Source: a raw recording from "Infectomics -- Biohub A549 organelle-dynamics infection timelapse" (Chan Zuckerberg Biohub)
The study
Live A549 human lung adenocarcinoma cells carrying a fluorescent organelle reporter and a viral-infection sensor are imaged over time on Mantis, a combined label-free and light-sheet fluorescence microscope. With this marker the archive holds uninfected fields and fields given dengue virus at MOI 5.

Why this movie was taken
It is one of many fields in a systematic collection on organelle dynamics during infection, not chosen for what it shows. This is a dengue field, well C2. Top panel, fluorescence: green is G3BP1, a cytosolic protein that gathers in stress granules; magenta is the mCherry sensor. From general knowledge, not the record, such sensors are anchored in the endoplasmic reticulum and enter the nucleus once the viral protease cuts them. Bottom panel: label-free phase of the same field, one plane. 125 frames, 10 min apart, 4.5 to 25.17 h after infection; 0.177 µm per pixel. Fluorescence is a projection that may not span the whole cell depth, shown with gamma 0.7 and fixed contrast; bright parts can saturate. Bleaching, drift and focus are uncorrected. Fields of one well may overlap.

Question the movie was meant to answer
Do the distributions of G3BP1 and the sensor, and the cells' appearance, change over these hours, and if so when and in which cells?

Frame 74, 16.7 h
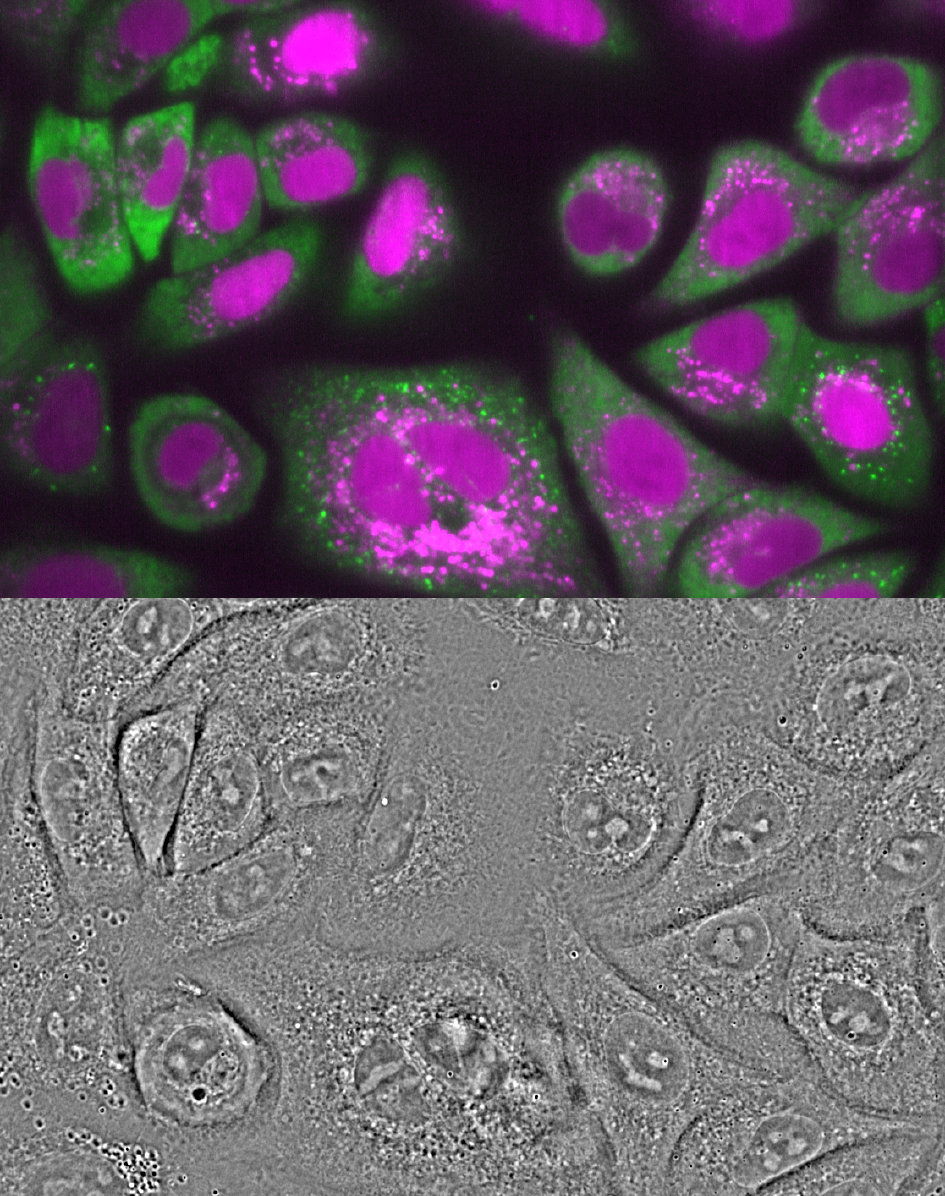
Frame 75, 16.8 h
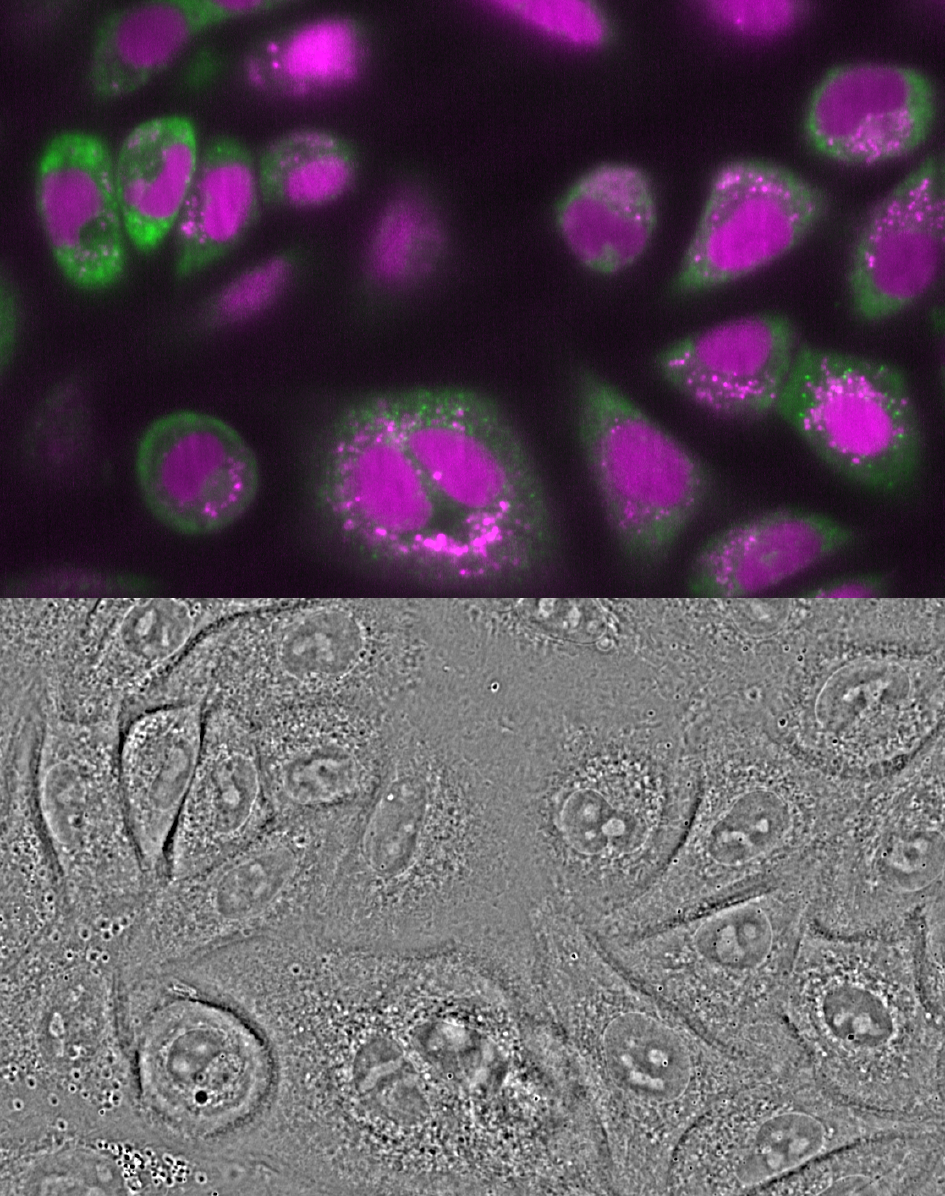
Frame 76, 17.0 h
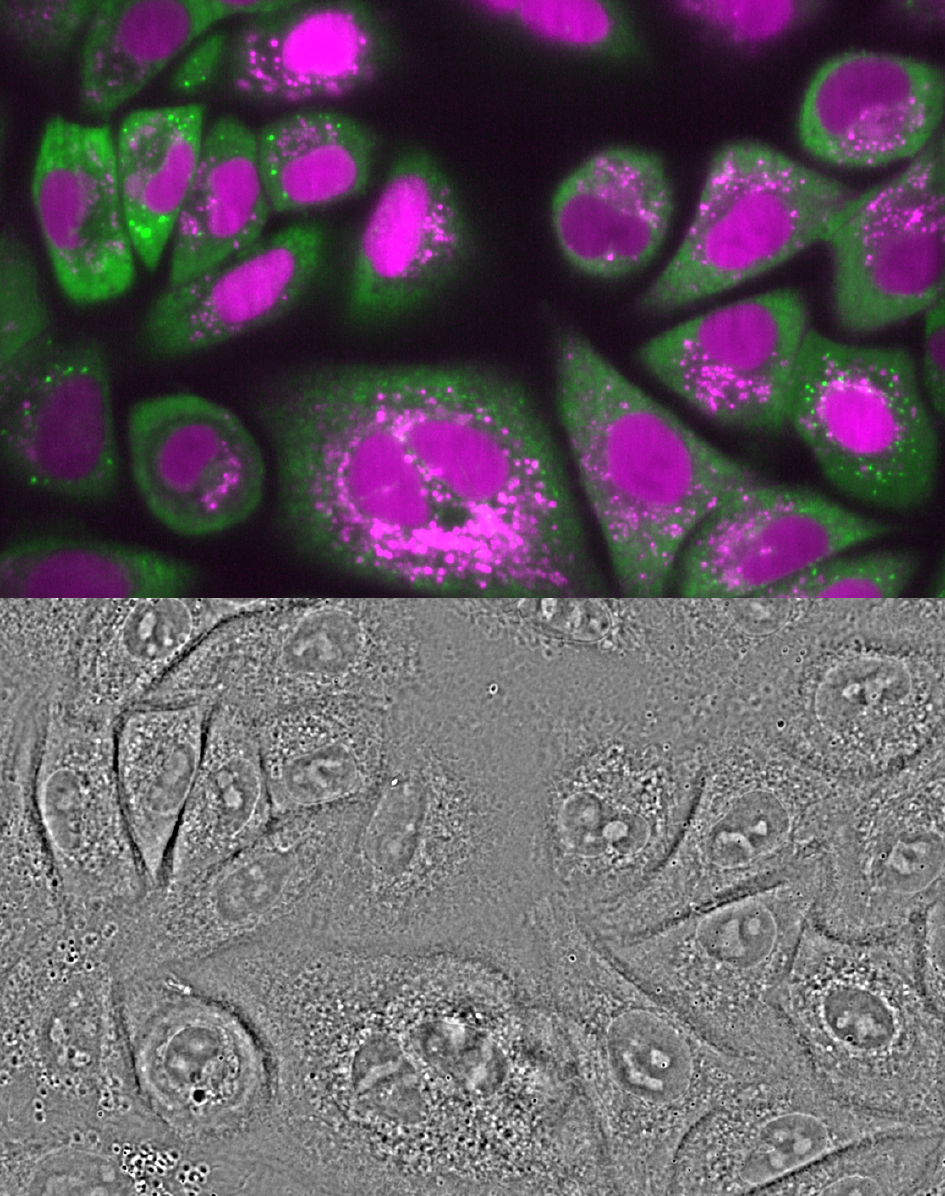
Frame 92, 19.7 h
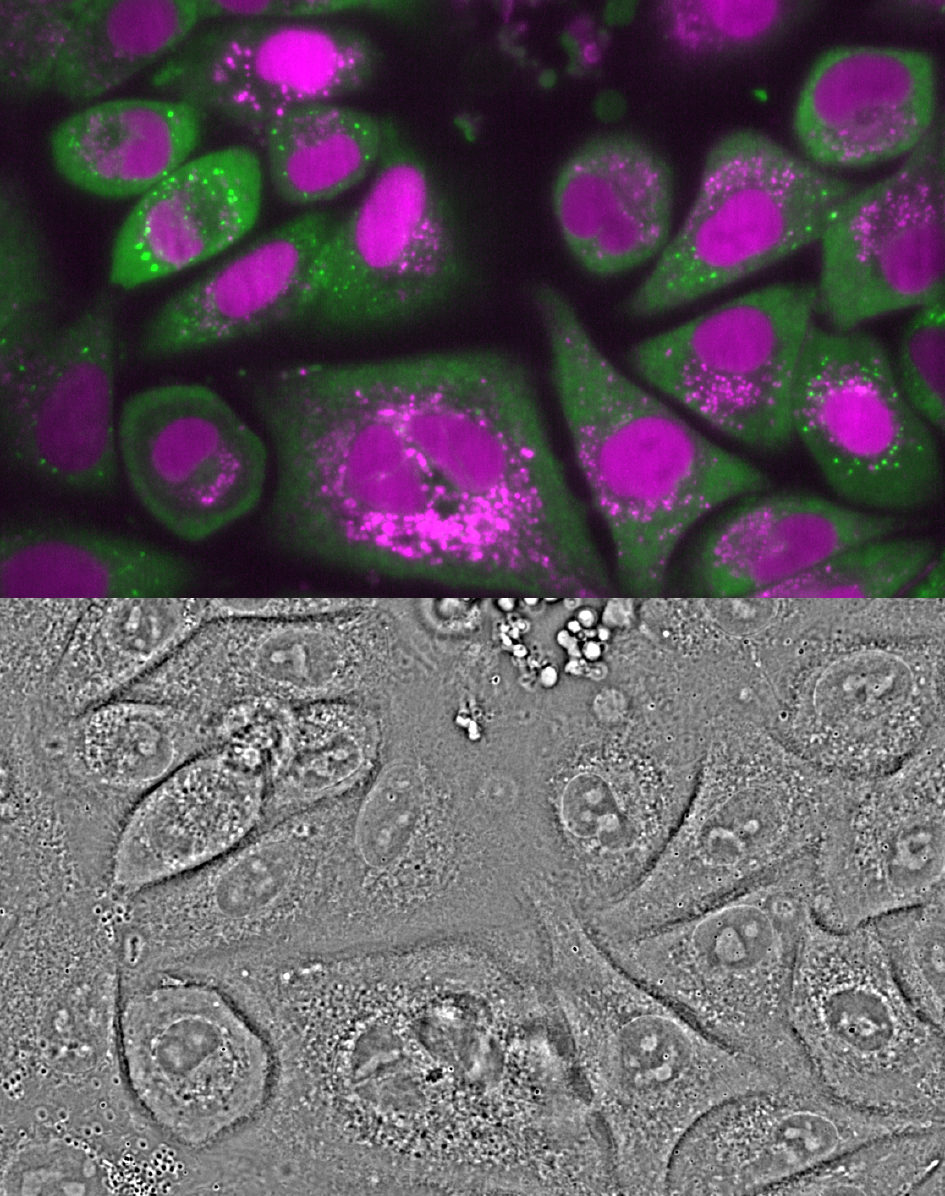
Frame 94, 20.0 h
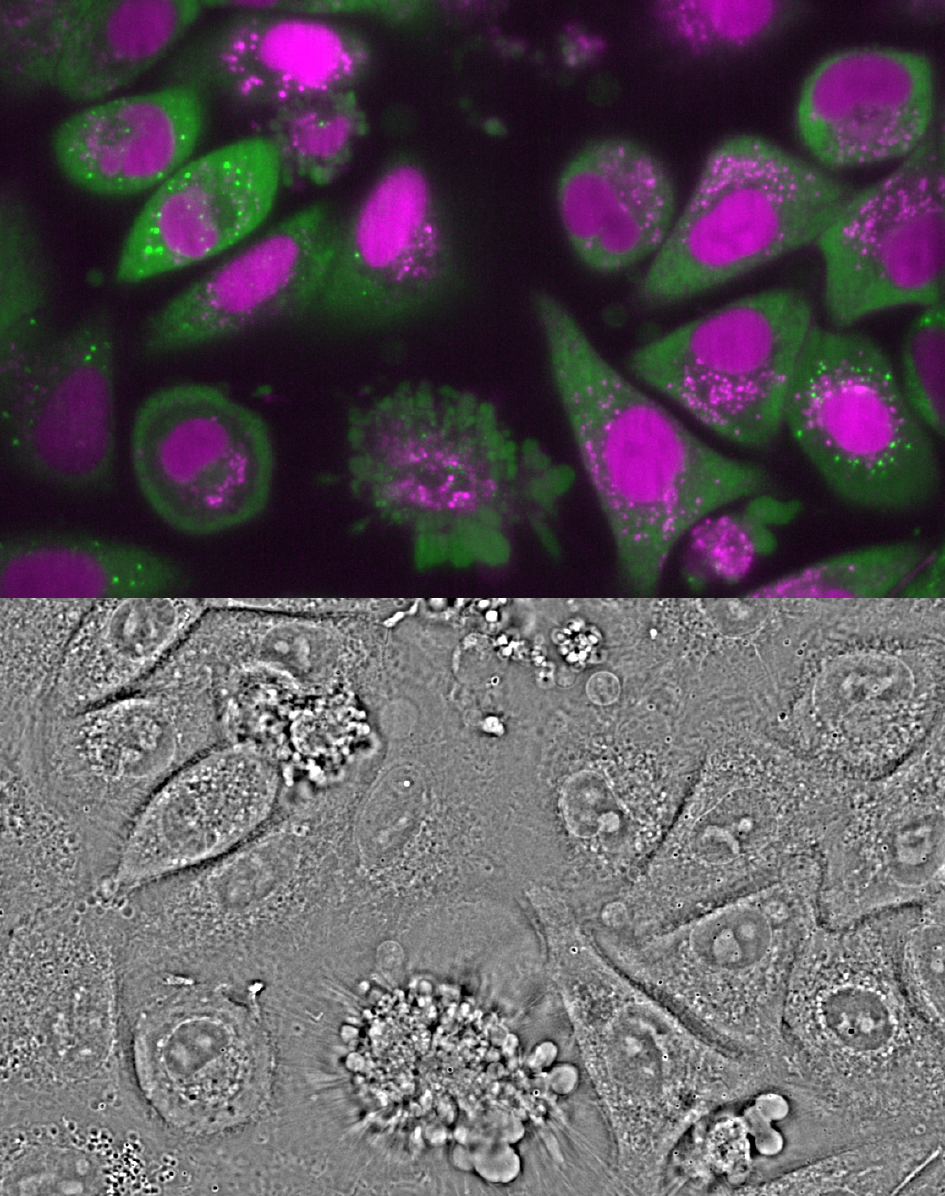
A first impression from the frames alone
Stress granules often dissolve, and in one cell re-form, before abrupt death. Seen: the puncta-packed cell condenses G3BP1 at about 16.0 h, is smooth from 17.2 h, re-forms granules at about 18.7 h, is smooth by 19.5 h and collapses by 20.0 h. The first upper-left cell to die, the tapering cell and the top-edge cell also become nearly smooth before collapse. The elongated upper-left cell loses large granules, regains diffuse G3BP1 and lives, while the left-edge and second upper-left cells die with granules still present. Known: dengue has been reported to give sporadic, oscillating granules in Huh7 cells (PMC5225315). Inference: dissolution may be a branch point, either translation restart or loss of the G3BP1 scaffold or its regulation on the way to death.

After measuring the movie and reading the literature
Stress granules come and go before death
In dengue-exposed lung cells, stress granules can dissolve and re-form within hours, but of 14 granule-bearing cells seen to die, 8 still had clear granules, 2 had few and only 4 were smooth, so disappearance does not reliably precede death.

The decisive test, granule loss per hour in dying cells against time-matched survivors through full depth, was not run, and no marker of translation or caspase activity exists here. What can be counted speaks against the general claim: of 14 granule-positive deaths scored by eye in three fields of one well, 8 cells still had clear granules, 2 had few and 4 were smooth.

Seen: G3BP1 granules are reversible. The puncta-packed cell turns granular at frame 70, is smooth at 77, weakly granular again at 86-90, smooth at 91-93 and blebbing at 94. The first dissolution takes about 10-20 min with an unchanged median (0.191). The median later falls to 0.118 by frame 90, so loss or thinning before the final smooth phase is not excluded. The frame-75 focus jump does not produce the change by itself: granules are visible at 76.

The reader's other examples are mixed. The top-edge cell cannot be scored, being mostly off the field and granular as it contracts into view. The first upper-left cell keeps two or three granules. The tapering cell nearly clears over about 3 h. The second upper-left cell dies with granules, as stated, but had dissolved and re-formed them in its last 50 min. Two cells the reader missed do clear before death, which favours the reader.

The other two dengue fields of this well show different cells. In one, a bottom-left cell clears at frames 70-74 and dies at about 84 while its neighbour stays granular. In the other, five cells die with granules still present. Some cells die without visible granules. Two survivors lose granules and later show some again. Uninfected fields show almost none by eye, though my automatic count could not confirm this.

The archive's projection may miss part of a cell's depth. That can explain the top-edge cell and contribute to slow declines, but not easily the abrupt double cycle beside sharp, granular neighbours.

Inference (about 70 percent): asynchronous granule cycling with death in either phase. A branch point towards death is not supported, but a subset effect or moderate excess remains possible.

No paper accompanies the record. The nearest paper I opened, PMC5225315, cites sporadic oscillation with dengue in Huh7. Ruggieri 2012 on virus-induced oscillation could not be read. Three searches found nothing aligning dengue granule cycles with death. What remains new is the A549 case followed to death, mostly a negative answer.

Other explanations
1. Dissolution is a step or branch point toward death (about 15 percent). For: 4 of 14 smooth and 2 of 14 sparse; one cell smooth for about 10 frames before dying. Against: 8 of 14 die with granules; one re-forms them in its last 50 min; survivors also lose them. Without time-at-risk rates a moderate excess cannot be ruled out.
2. Loss of the G3BP1 scaffold by proteolysis as the general cause (about 5 percent). For: falling median in the multinucleate cell before its last smooth phase. Against: first dissolution has no fall, granules re-form, puncta are seen in corpses (their identity is unknown). Fluorescence cannot tell intact from cleaved protein.
3. Sampling, focus or cell shape (about 10 percent as the main account). It explains the top-edge cell's apparent smoothness and could contribute to the slow declines (tapering cell, small round survivor, elongated survivor). Unlikely for the multinucleate cell (two cycles, sharp outlines, neighbours still granular) or the field_C_2_001000 dying cell (its neighbour keeps granules).
4. The focus jump at frame 75 (seen in two C2 fields) reflecting a well-wide disturbance: could have triggered changes at 76-77, when the multinucleate cell lost and the second upper-left cell gained granules. Opposite directions, and events far from frame 75, argue against it as the general cause.

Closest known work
Nearest opened: PMC5225315 (passages read). Same: dengue infection; cites earlier work for 'few sporadically oscillating SGs' in Huh7; translation repression also shown in A549. Differs: its own granule assay found no eIF3B granules in dengue-infected Huh7 cells, and the passages read do not align granules with death. What is left as new: G3BP1 granule cycles in dengue-exposed A549, followed to each cell's death.
PMC3873964, Ruggieri 2012 (tried, not open; title from the reference list): 'Dynamic oscillation of translation and stress granule formation mark the cellular response to virus infection'. Likely closest for the cycling; contents not checked.
PMC3832613 (abstract excerpt only): coxsackievirus B3 granules form early and are then actively disassembled with G3BP1 cleavage. Different virus, no claim seen about single-cell time of death.
PMC6613768 (abstract excerpt only): Zika disrupts arsenite-induced granules without changing abundance or integrity of granule proteins.

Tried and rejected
Label-propagation segmentation failed on bright neighbours and nuclear holes. Hand-placed ellipses include neighbours, texture and debris: the first upper-left cell's ROI counts rise after it is dead, and the second upper-left cell's counts do not clearly show the cycle seen in crops. State before death was therefore read by eye from dense crops, unblinded. Survivor boxes have baselines of about 5-10 spots from texture and neighbours; one box (field_C_2_000000 'f60' cell) gave no clear loss and was dropped. Whole-field counts fail as a control: uninfected fields read 6-52 where the eye sees almost no granules, so infected versus uninfected frequency is not quantified. Counts in several cells dip or jump near frame 118-119, suggesting a second brief focus change. Spliced frames: not tested. Saturation: no green pixel at 250 or above in the frames printed, though display gain saturates bright cells in crops. Bleaching: field green mean falls from 76 to 34, too slow for 10-20 min changes but not for slow declines. Infection state (nuclear sensor) was not scored per death.

